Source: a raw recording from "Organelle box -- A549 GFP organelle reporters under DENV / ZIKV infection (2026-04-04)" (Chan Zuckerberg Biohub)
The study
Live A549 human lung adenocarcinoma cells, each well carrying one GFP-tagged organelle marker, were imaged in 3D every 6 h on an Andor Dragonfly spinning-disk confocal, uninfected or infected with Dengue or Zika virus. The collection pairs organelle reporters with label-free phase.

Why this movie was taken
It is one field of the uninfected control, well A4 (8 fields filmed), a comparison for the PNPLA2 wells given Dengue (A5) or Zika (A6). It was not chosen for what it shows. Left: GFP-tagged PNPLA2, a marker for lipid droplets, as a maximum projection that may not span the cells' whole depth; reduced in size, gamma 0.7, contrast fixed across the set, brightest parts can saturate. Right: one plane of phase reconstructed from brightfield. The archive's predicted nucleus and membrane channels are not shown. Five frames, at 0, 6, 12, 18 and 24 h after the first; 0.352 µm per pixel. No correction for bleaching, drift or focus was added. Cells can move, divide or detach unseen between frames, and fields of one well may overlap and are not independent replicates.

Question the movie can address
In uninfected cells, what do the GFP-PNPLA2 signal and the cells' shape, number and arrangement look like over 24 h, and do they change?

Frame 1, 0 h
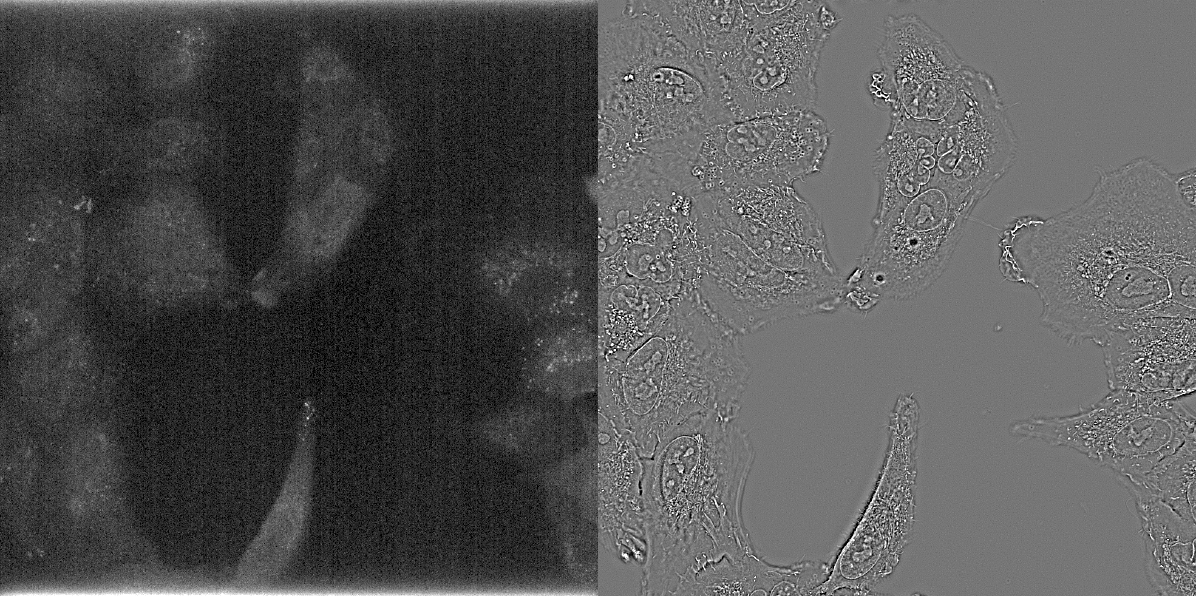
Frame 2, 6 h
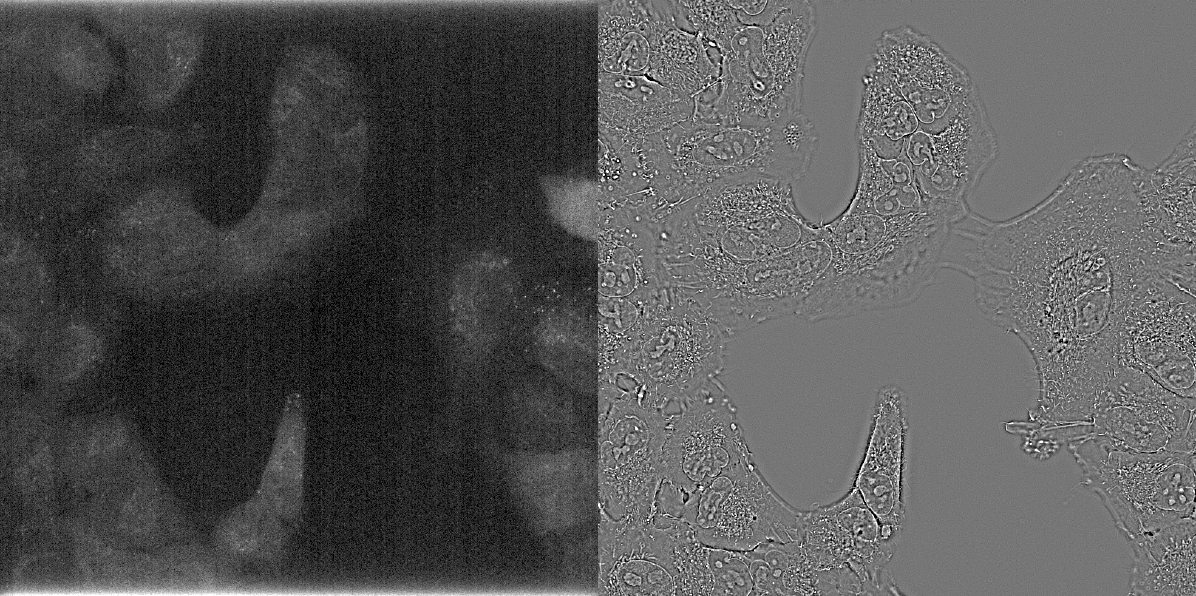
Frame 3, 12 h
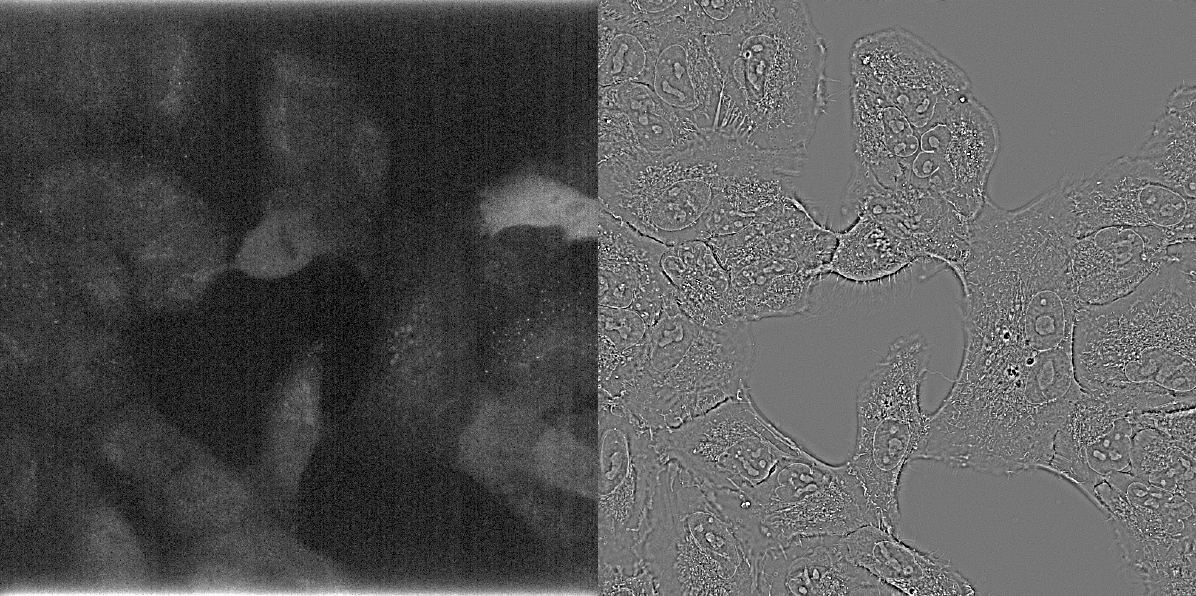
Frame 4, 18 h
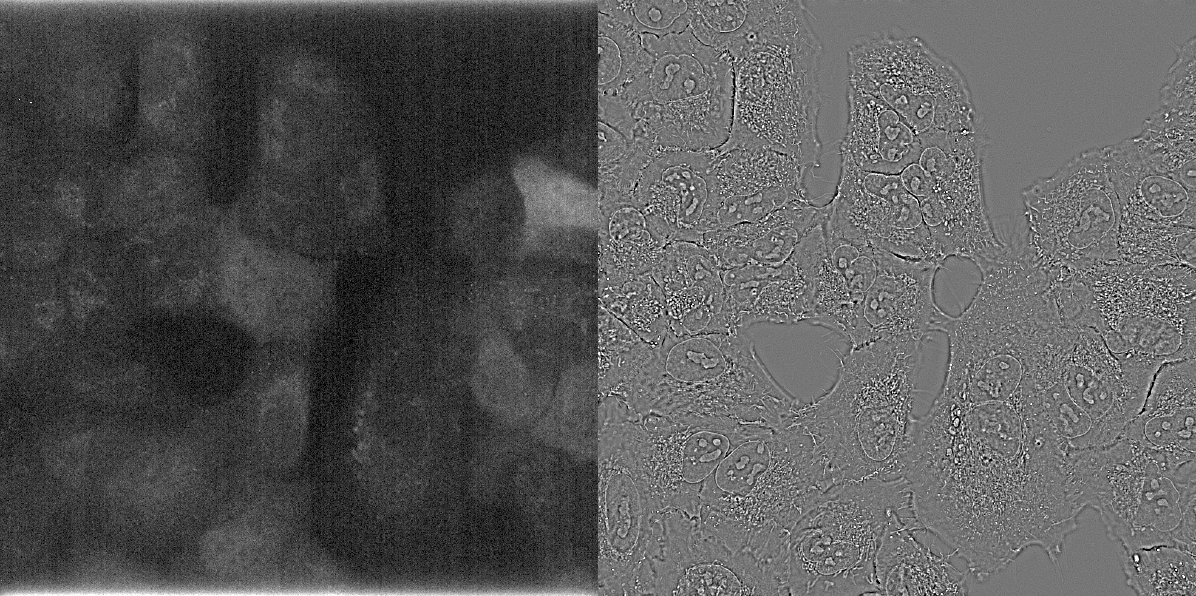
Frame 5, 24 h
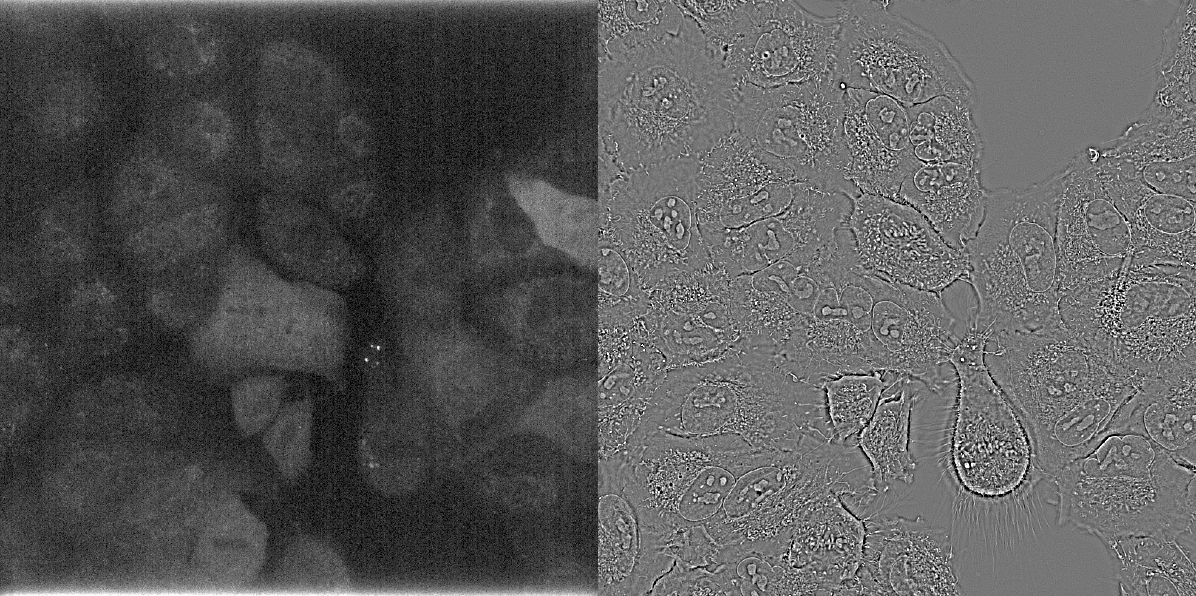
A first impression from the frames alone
PNPLA2-bearing droplets stay on one flank and split into two unequal groups as the binucleate cell contracts. Seen: coarse PNPLA2 spots, some ring-like, lie beside the nuclei at 12 h and line up along the flank facing the spindle cell at 18 h. At 24 h a few very bright compact spots sit in the narrow neck, and a second cluster stays on that same flank of the teardrop body. Refractile bodies match both groups. Established: droplets move on microtubules and can cluster. Inference: contraction, probably mitotic, sorts the droplets instead of spreading them evenly. If the cell divides, the daughters could inherit unequal lipid stores, and the neck group could be left out of the spindle region. The added brightness may be crowding or fusion, not more enzyme.

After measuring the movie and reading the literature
Fat-droplet spots in a dividing cell's tail
In one lung cancer cell that had probably had two nuclei and was rounding up to divide, roughly 60% of the detected fat-droplet marker signal sat in a narrow tail far from the chromosomes, with a smaller cluster in the round body.

What cannot be tested comes first. The movie shows no division, has 6 h gaps and a projection without depth, so inheritance, droplet movement and cause remain open, and everything below rests on one cell.

The observation holds. At 12 h a thin cell with two nuclei carries coarse GFP-PNPLA2 spots left of its nuclei; at 18 h six form a column on that flank beside refractile vesicles; at 24 h the cell in that place is a teardrop with four bright spots in its neck and a second group in its body. The neck holds 59% of the detected spot signal with every detection counted, 66% without the two weakest body spots. One body spot is on the other flank. Sidedness is weak evidence, since most cytoplasm at 12 h is on the left (p 0.22) and the 18 h value is modest (p 0.027); clustering is clearer, though the spots were picked as a group.

The reader's guess of a mitotic contraction is supported. A band about 21 µm long crosses the body, coarse in phase and dark in diffuse GFP, and the dip at that level exceeds the variation elsewhere along the cell; a second rounded cell in this movie shows a similar dark bar. Retraction fibres surround the body and no interphase nucleus remains. That one plate holds both nuclei's chromosomes is inference.

The neck appears continuous with the body in phase and diffuse GFP, but a maximum projection could place a neighbour's spots over it. Saturation, focus and a thin neck could exaggerate the brightness; the spots themselves are not made by scaling.

The plate lies across the long axis, so the neck sits on the predicted spindle axis, about 33 µm from the plate centre. It is outside the spindle region, as the reader suggested. At 18 h only one clear spot lay near that place, so the neck group moved there, brightened, or belongs to something else.

No special sorting is needed. One non-dividing spindle cell holds spots in its narrow tip, and two rounded cells in another control field have peripheral spots. None of 8 other rounded or dividing cells or pairs in six movies has a droplet group in a neck, but few have a tail.

The record does not mention this. The nearest paper opened describes droplet-filled, incompletely retracted processes at mitotic rounding in melanoma cells (PMC10799373). What is left is a single A549 example with another marker and two nuclei beforehand.

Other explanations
(a) Neck spots in an overlapping neighbour or debris: about 15%. For: projection gives no depth, the tip touches neighbours, and there was no coarse group there at 18 h. Against: phase bodies inside the neck outline; diffuse GFP continuous with the body.
(b) Non-mitotic contraction or death: about 5%. Against: plate, GFP dip, fibres, no blebs.
(c) Another cell at 24 h: about 10%; not trackable across 6 h.
(d) Active mitotic sorting towards one pole: about 8%. For: the neck is on the predicted spindle axis. Against: one cell, no time course; trapping suffices.
(e) More enzyme, fusion, crowding, focus or a thinner neck as the cause of brightness: cannot be told apart. The total rises about 1.7-fold, which crowding of the counted spots alone need not explain, but dim droplets below threshold could.
These overlap and are not meant to sum to 100%.

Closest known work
PMC10799373 (opened) is the nearest. Same: in FEMX-I melanoma cells lipid droplets concentrate at cell extremities; at mitotic rounding an incompletely retracted process keeps a droplet-filled end joined to the body, then is reabsorbed or shed as an extracellular lipidosome. Differs: neutral-lipid dyes and perilipin-2, bipolar or tripolar cells, minute-scale imaging; the text search found no match for A549, binucle-, tetraploid, PNPLA2 or ATGL. Left as new: the same kind of arrangement in one A549 cell, with GFP-PNPLA2, after two nuclei. Shedding or reabsorption is not seen here.
Abstract openings only: PMC4872764 (elongated mitotic cells in 3D divide along the long axis) and PMC4910015 (edge retraction correlates with the spindle axis), no droplets; PMC12829991 (partitioning in colon cancer cells); PMC11076292 (mitochondria mixed in metaphase).

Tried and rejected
Corrected from the first version: spot selection had dropped weak detections, so the neck share falls from 66% to 59% when all are kept; one body spot is on the opposite flank; a lone 18 h spot near the future neck is now reported. Noise was rejected by negative peaks. Whole-frame drift estimates scattered too widely to use. Phase brightness at spots is a poor test. One script failed and was rerun. Edge glow gives false spots at y~595.
Could not be run: tracking through 6 h gaps, depth from the z-stack, DNA or membrane channels, droplets per daughter. Searches found little beyond PMC10799373.

